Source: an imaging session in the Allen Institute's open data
# Two groups of motor cortex cells were made to fire, one earned water, and both faded alike

If ten cortical neurons fire together and water follows every time, they might be expected to bind into a stronger unit. This session tested that idea with a built-in comparison. A laser drove two groups of ten excitatory neurons in the same patch of motor cortex. One group's bursts always brought water and the other's never did.

The rewarded group gained nothing measurable. Apparent connections among its cells fell to 44% of their starting strength, and those in the unrewarded group fell to 43%. The fall had begun before the first reward. These responses may not be synaptic at all, since the three that ran between the groups disappeared when the source cell fired with its nine partners. Both groups also responded less when driven again within seconds.

## The cells and the experiment

The cells lay 125 micrometres deep in primary motor cortex, in upper layer 2/3, of a head-fixed, seven-month-old female mouse. Excitatory neurons in this layer contact one another sparsely and share a dense pool of inhibitory interneurons. Their connections are a candidate site for motor learning. When mice learn to move a water spout by raising the activity of one neuron, the influence of local cells on each other changes (Daie and colleagues, 2026 preprint, PMC12991118).

Here the laser supplied the activity. The mouse's excitatory neurons carried both the calcium indicator GCaMP6m and the light-gated channel ChRmine, so they could be watched and excited with two infrared beams. Twenty hand-picked cells were followed at 16.5 frames per second. Activity is given as ΔF/F, the rise in fluorescence relative to rest, so that 1 means a doubling. Values after ± are standard errors.

The session lasted about 25 minutes. First the cells were probed one at a time with brief flashes, in shuffled order, one every 0.64 seconds and about 25 times each. Eleven minutes of pairing followed. Every 5 to 10 seconds one of the two groups received a train of light that held it active for about 1.8 seconds. The rewarded group's fluorescence controlled a motorised spout, which gave water at the first lick. All 38 trains to that group brought water, and none of the 48 to the other did. Finally the single-cell probes were repeated.

Stimulus identity was read from the cells' own responses. The mouse's earlier training is not recorded, and no pupil or body video was available.

## Ten cells firing hard do not recruit the other ten

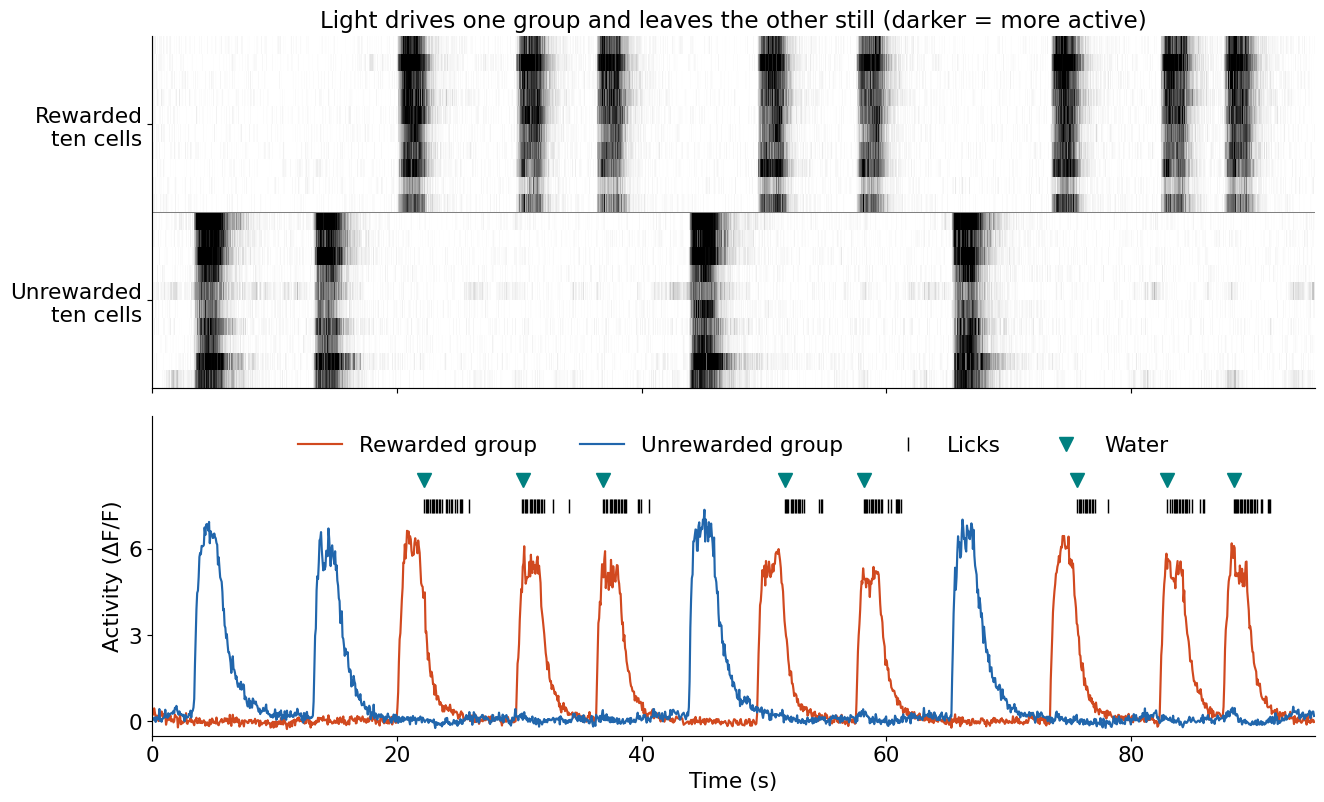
A train raised the typical target cell to a ΔF/F of about 5, and the other group barely noticed. Over the first 0.4 seconds the rewarded cells changed by −0.003 ± 0.007 when the unrewarded group fired. In the opposite direction the change was −0.004 ± 0.011. No single cell's average moved by more than about 0.06. These flat traces also show that the large signals were not stimulation light leaking into the detector, or a glow shared across the tissue.

Left alone, most of the cells were quiet. Between their own trains, 16 of the 20 spent under 2% of the time above a ΔF/F of 0.6. Every reward in the session followed a laser-driven burst.

Such containment fits what is known of layer 2/3. One excitatory synapse is usually far too weak to fire its target, and a burst in several cells also recruits inhibition. In visual cortex, driving ten cells suppresses the rest by about 0.01 on average (Oldenburg and colleagues, 2024, PMC10774145). An effect that small would be hidden here, because silent cells have little calcium signal to lose. This session rules out strong spread between these groups, but it cannot rule out inhibition.

## Some cells have followers, which may not be synaptic partners

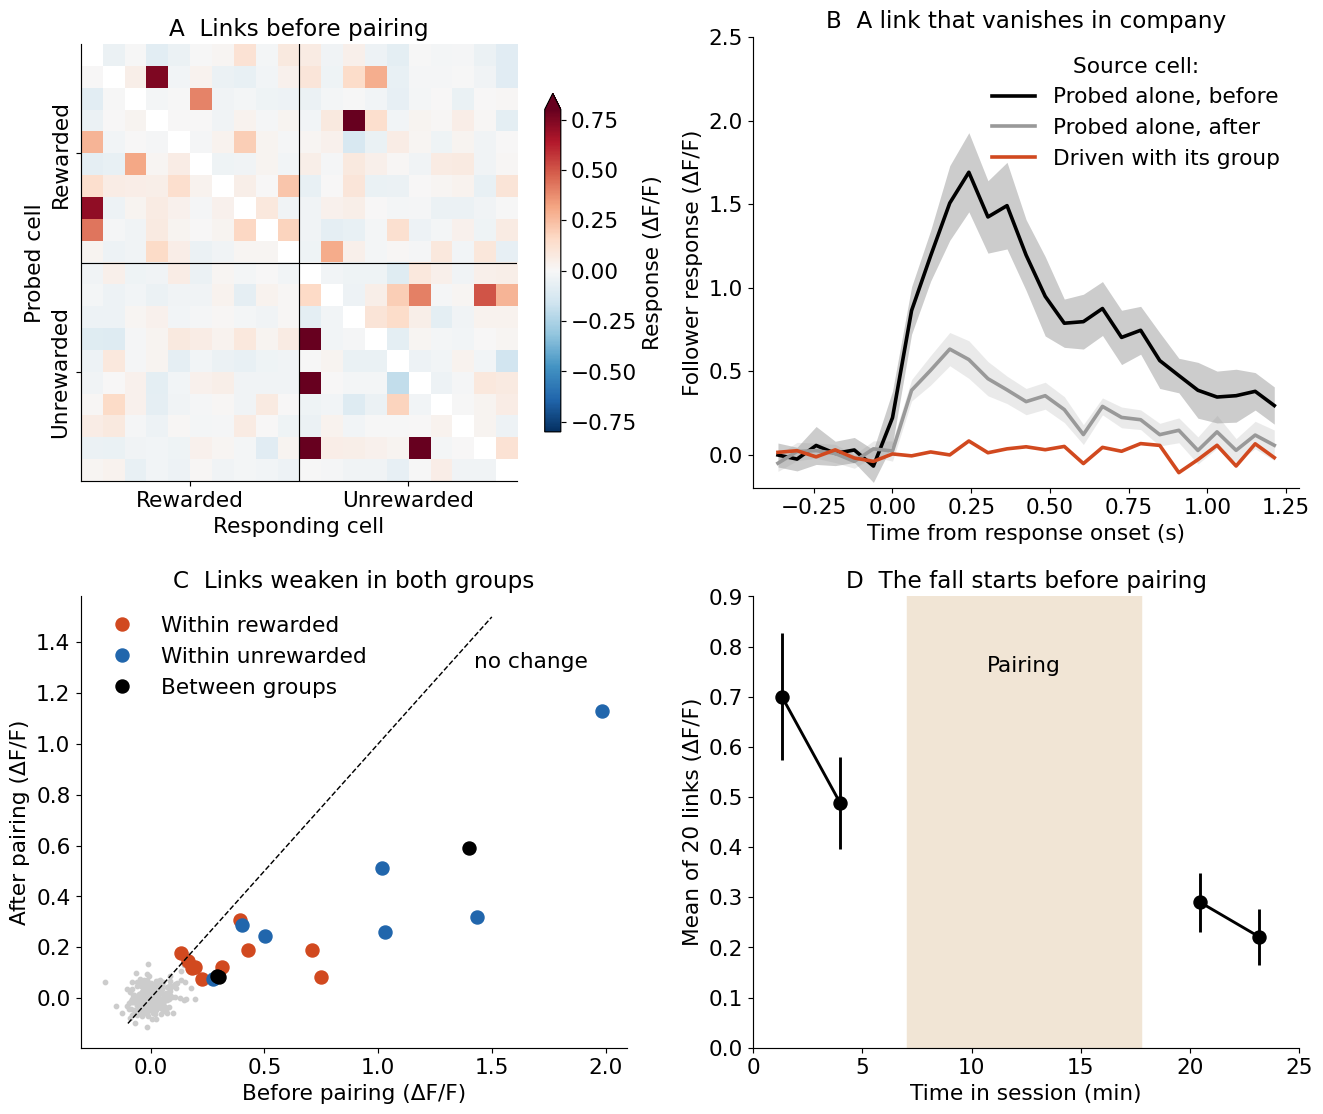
Probing one cell at a time gave a different picture. The probed cell responded with a ΔF/F of about 5.5, and in some cases a second cell reliably rose too. I call such a pair a link, without assuming a synapse. Of the 380 possible directed pairs, 20 (5%) were excitatory links that stood out against shuffled trials (panel A). The median follower response was 0.40, or 7% of that cell's response to being probed itself. The largest reached 36%.

All 20 links were still positive in the second round of probes. They were also mostly one-way. Only one pair of cells was linked in both directions, which argues against simple overlap of two cells' images. Seventeen links lay within a group, where random grouping would give nine or ten (p = 0.001). That bias preceded the day's pairing. The groups may have occupied different parts of the field, or been used on earlier days. Cell positions were not available to check.

Only the three links that crossed between groups could be tested during pairing, when their source cells were driven and their followers were not. The strongest follower rose by 1.40 when its source was probed before pairing, and by 0.59 afterwards. When the same source fired with its group, the follower rose by 0.02 ± 0.03 (panel B). The other two links gave 0.01 and −0.03, a weaker test because they ran down anyway, from about 0.30 to below 0.1. All three sources reached ΔF/F levels of 5 to 8 and stayed there for over a second.

So a burst in the source cell was not enough to move its follower. Ten active cells may recruit inhibition that cancels the excitation from one. Or the follower may need a faster burst, since the strongest link's source rose only about half as fast in a train as in a probe.

I think stray light is more likely. The probe and the train used different light patterns and power settings, and the rig's automatic log lists four sites per probe, although only one recorded cell responded fully. A probe could have grazed a follower's cell body or dendrite that the group pattern missed. The largest links are also much stronger than one would expect from a single cortical connection. Timing does not settle the matter. In the eight strongest links, followers rose within about 3 ± 7 milliseconds of the time they took when probed directly, which fits either light or one synapse.

## Reward did not visibly strengthen or protect the links

Whatever carries the links, they weakened. Nineteen of the 20 were smaller after pairing, and together they kept 42% of their strength (panel C, with unlinked pairs in grey). This is not an effect of having picked the largest early responses. Links chosen on half of the early probes and measured on the other half gave the same 42%, and even links chosen for being clear after pairing had fallen to 53%.

The ten links within the rewarded group kept 44%, and the seven within the unrewarded group kept 43%. The close match is partly luck, since so few links leave room for a difference of about 25 percentage points either way. The rewarded group's links also started at less than half the size. Its previously unlinked pairs changed by −0.002 ± 0.006, and none became a link.

The decline did not wait for pairing (panel D). The average link fell from 0.70 to 0.49 between the two halves of the first round of probes, with 19 of the 20 dropping. It stood at 0.29 and then 0.22 in the halves of the last round. A plain comparison of before and after would have suggested that firing together depresses connections. The time course points instead to a running down that was already under way, through repeated light, drifting focus or a change in the mouse's state.

Direct responses fell much less, to a median of 85% of their earlier ΔF/F. A threshold could explain the difference. A cell in the centre of the beam probably receives far more current than it needs. A cell that receives only a little stray light or synaptic input can lose most of its spikes after a modest loss of drive.

This result does not show that pairing can never change these cells. In slices of visual cortex, repeated coactivation first depressed synapses and strengthened them only after a rest, while also raising excitability (Alejandre-García and colleagues, 2022, PMC9197391). Here the last probe came within seven minutes of the end of pairing. Slower changes, changes below spike threshold and changes in unrecorded cells would all have been missed.

## A recently driven group responds less for tens of seconds

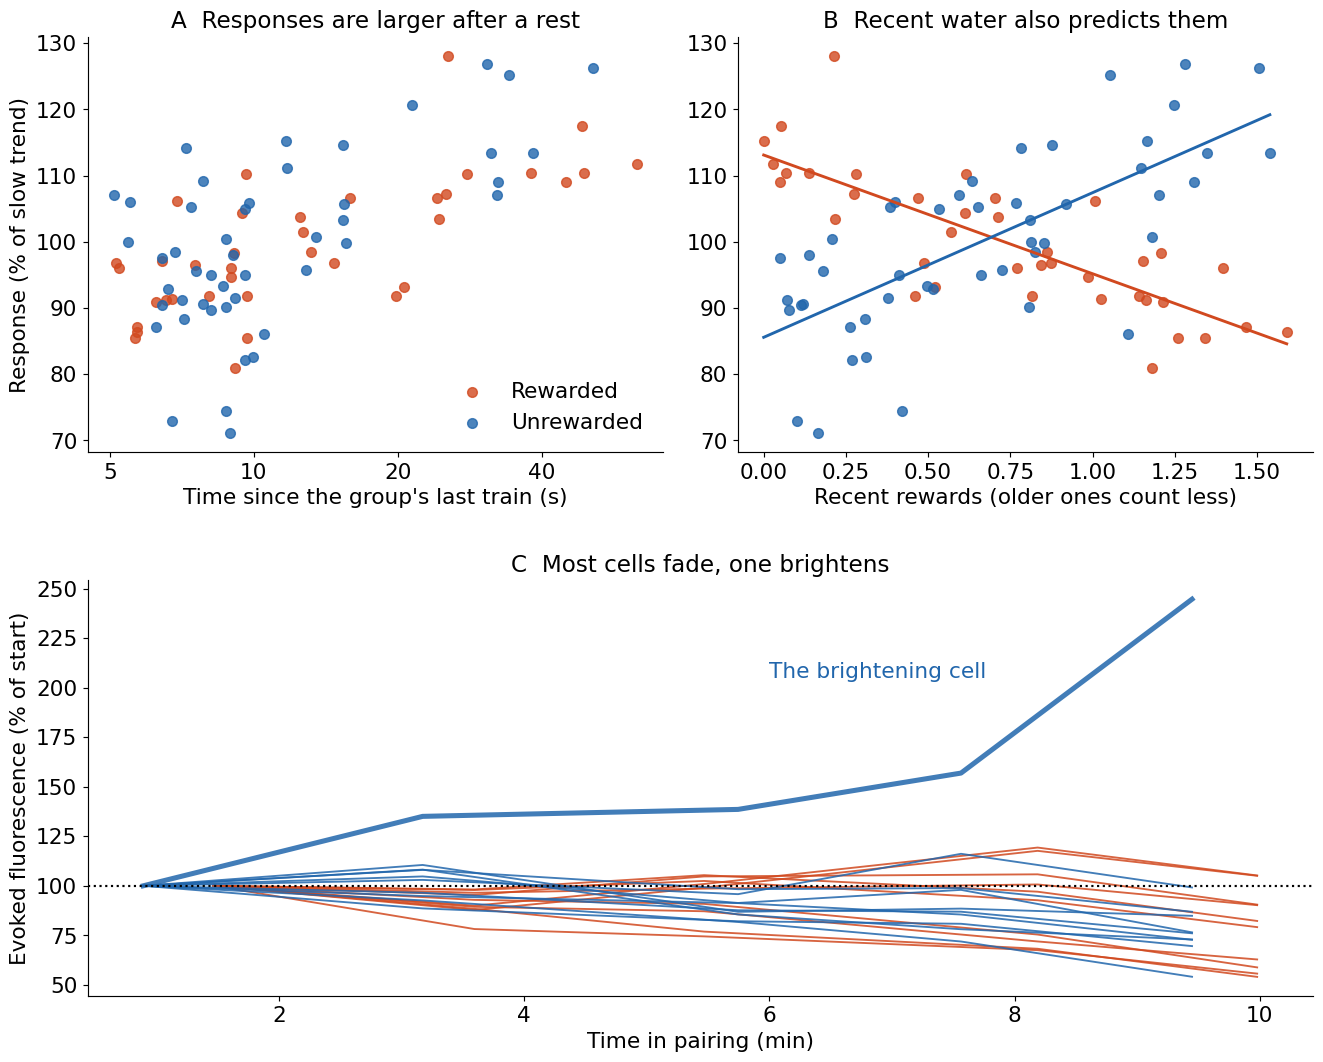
Because the groups were driven in irregular order, each sometimes rested for 5 seconds and sometimes for about a minute (panel A). Responses that came within about 10 seconds of the same group's last train were smaller than those after more than 20 seconds, by 15% in the rewarded group and 21% in the other. By the fourth train in a row the response was 22% below the first.

Each train behaved as if it left a deficit that decayed with a time constant of about 14 seconds (95% interval, 11 to 19). All 20 cells showed the effect. Recent history and a slow downward trend together predicted 69% of the variation in trains held out of the fit, against 31% for the trend alone. Brief probes cost much less: a probe 4 to 8 seconds after the last one gave a response only 3 to 5% smaller than a rested one.

The simplest reading is that each group tires. Trains to the other group added no depression, which argues against a shared, lingering inhibition. But rest is entangled with water, because the unrewarded group rested exactly when the mouse was being rewarded. Recent water predicted smaller responses in the rewarded cells and larger ones in the unrewarded cells (panel B). For the unrewarded cells it was the better predictor, accounting for 66% of the variation against 57% for their own history, each with the trend included. Arousal or a shift in focus after drinking may therefore contribute.

If the cells do tire, one candidate is desensitisation of the light-gated channel. A different channel, C1V1, loses responsiveness when trials come 30 seconds apart or less, although ChRmine is thought to recover faster (Russell and colleagues, 2026, PMC12831606). Neurons also become less excitable after long bursts, through slow potassium currents and the sodium pump. Calcium imaging alone cannot separate these causes.

## Most cells fade over minutes, but one more than doubles

On top of these quick changes, the evoked fluorescence of 14 cells declined reliably through pairing. Three cells held steady and three grew (panel C). The rewarded group lost 22 ± 3% per ten minutes. The unrewarded group lost a similar 27 ± 4% without one exceptional cell, or 15% with it.

Part of the fade is probably optical. Between the two rounds of probes, resting fluorescence fell by a median of 14%, as bleaching or a slow shift in focus would cause. Sideways brain motion was small, under 1.6 micrometres in 95% of samples, and did not reliably predict the size of the responses to trains. Motion in depth was not measured. The imaging beam itself can also speed channel desensitisation, as the C1V1 study suggests.

The exceptional cell's evoked fluorescence grew 2.4-fold from its first ten trains to its last ten, with the steepest rise near the end. It looks like the one potentiated neuron of the session, but its resting glow grew too. Between the rounds of probes its evoked signal rose 1.9-fold and its resting signal 1.7-fold, leaving its ΔF/F only 10% higher. The link onto it weakened like the rest.

A cell that simply fired more spikes would not scale in this way. My guess is that a brighter structure drifted into focus, or that repeated illumination altered the cell or its indicator. Its signal was the slowest of the 20 to decay from the start, but grew no slower, which argues against a cell becoming flooded with calcium.

The fade could also reverse briefly. In the 20 seconds after the largest jolt of the brain, during the final probes, direct responses ran 11% above their trend. Arousal after a body movement could do that, but so could a shift in focus. A smaller jolt in the first round was followed by a rise of only a few percent.

## Drinking dents a response that the laser is still driving

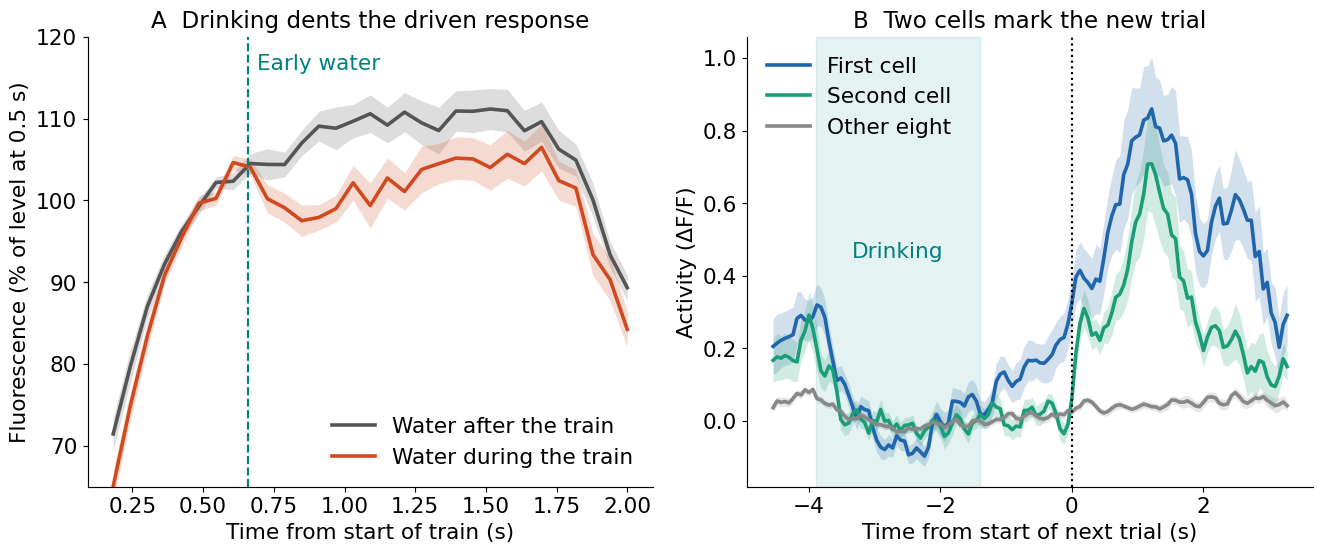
What seems to be a quirk of the apparatus separated stimulation from reward. When the rewarded group fired twice running, the spout usually set off at once and water came about 0.66 seconds into the train. After a train to the other group, the spout waited 1.8 seconds and water came at about 2.3 seconds. There were 19 early and 18 late rewards, and one in between.

When water came early, the driven cells' fluorescence dipped just as licking began (panel A). Relative to its level half a second into the train, it was 8% lower than on late-water trials (p = 0.002 against shuffles). Four cells lost 11 to 20%, while two lost nothing. Early-water trains were also repeats, but fatigue is an unlikely cause, because repeated trains to the unrewarded group showed no such dent. The resting cells of that group dimmed by only about 1% at the same moment, though by about 5% half a second later.

Licking may therefore bring inhibition, or withdraw excitation, strongly enough to compete with the laser. The rival is mechanical. The brain shifted sideways by about 0.3 micrometres during drinking, and a shift in depth could move cells out of the imaging plane or the stimulating spot. The uneven effect across cells would suit either account.

The mouse gave no sign of using the imposed burst as a warning. Its first lick came a median of 0.48 seconds after the spout set off, with or without 1.8 seconds of notice. This is a weak test, since the spout took about 0.4 seconds to arrive and licks into the air went undetected. The mouse's eagerness did wane, from about 21 licks per reward over the first ten rewards to 11.5 over the last ten.

## Two unrewarded cells follow the task on their own

Only the unrewarded cells were free of stimulation around drinking, and two showed clear natural activity (panel B). Both were silent during drinking. Both became active when the next trial began, with the spout withdrawing and a cue sounding, and they peaked a little over a second later. Their mean ΔF/F from 0.5 to 2 seconds into the trial was 0.68 and 0.46. It exceeded their drinking level on 30 and 28 of the 32 trials that could be measured free of their own stimulation.

Neither response arose at randomly shifted times (p < 0.001). The other eight cells of the group stayed below 0.1, so a general brightening of the tissue cannot explain it. The pattern also held more than 15 seconds after the cells' last train, which rules out a brief rebound from stimulation.

The two cells differed in detail. The first began to climb about a second before the trial, as licking wound down. The second stayed flat until the trial began and then jumped. Its response, measured against drinking, shrank from 0.69 in the first half of pairing to 0.16 in the second, while the first cell's fell only from 0.82 to 0.52.

A new trial always began about four seconds after water, so these cells could be following the end of drinking, the retreating spout, the cue or a movement. Their decline could reflect habituation or lessening thirst. Their silence during drinking fits the idea that drinking lowers the drive to some cells in this patch of cortex.

## What this session adds

In one mouse, 38 pairings of a forced ten-cell burst with water left no detectable advantage in those cells over a group that fired without reward. The large changes were shared by both groups: a drop of 15 to 20% on repetition that cleared over tens of seconds, a slower fade, and a loss of more than half the strength of the responses that look like connections. If those responses come from stray light, they track the cells' sensitivity to light and leave their synapses largely untested. One guess is that learning needs the inputs that normally cause a burst to be active, so that reward has synapses to credit. A burst made by light bypasses those inputs.

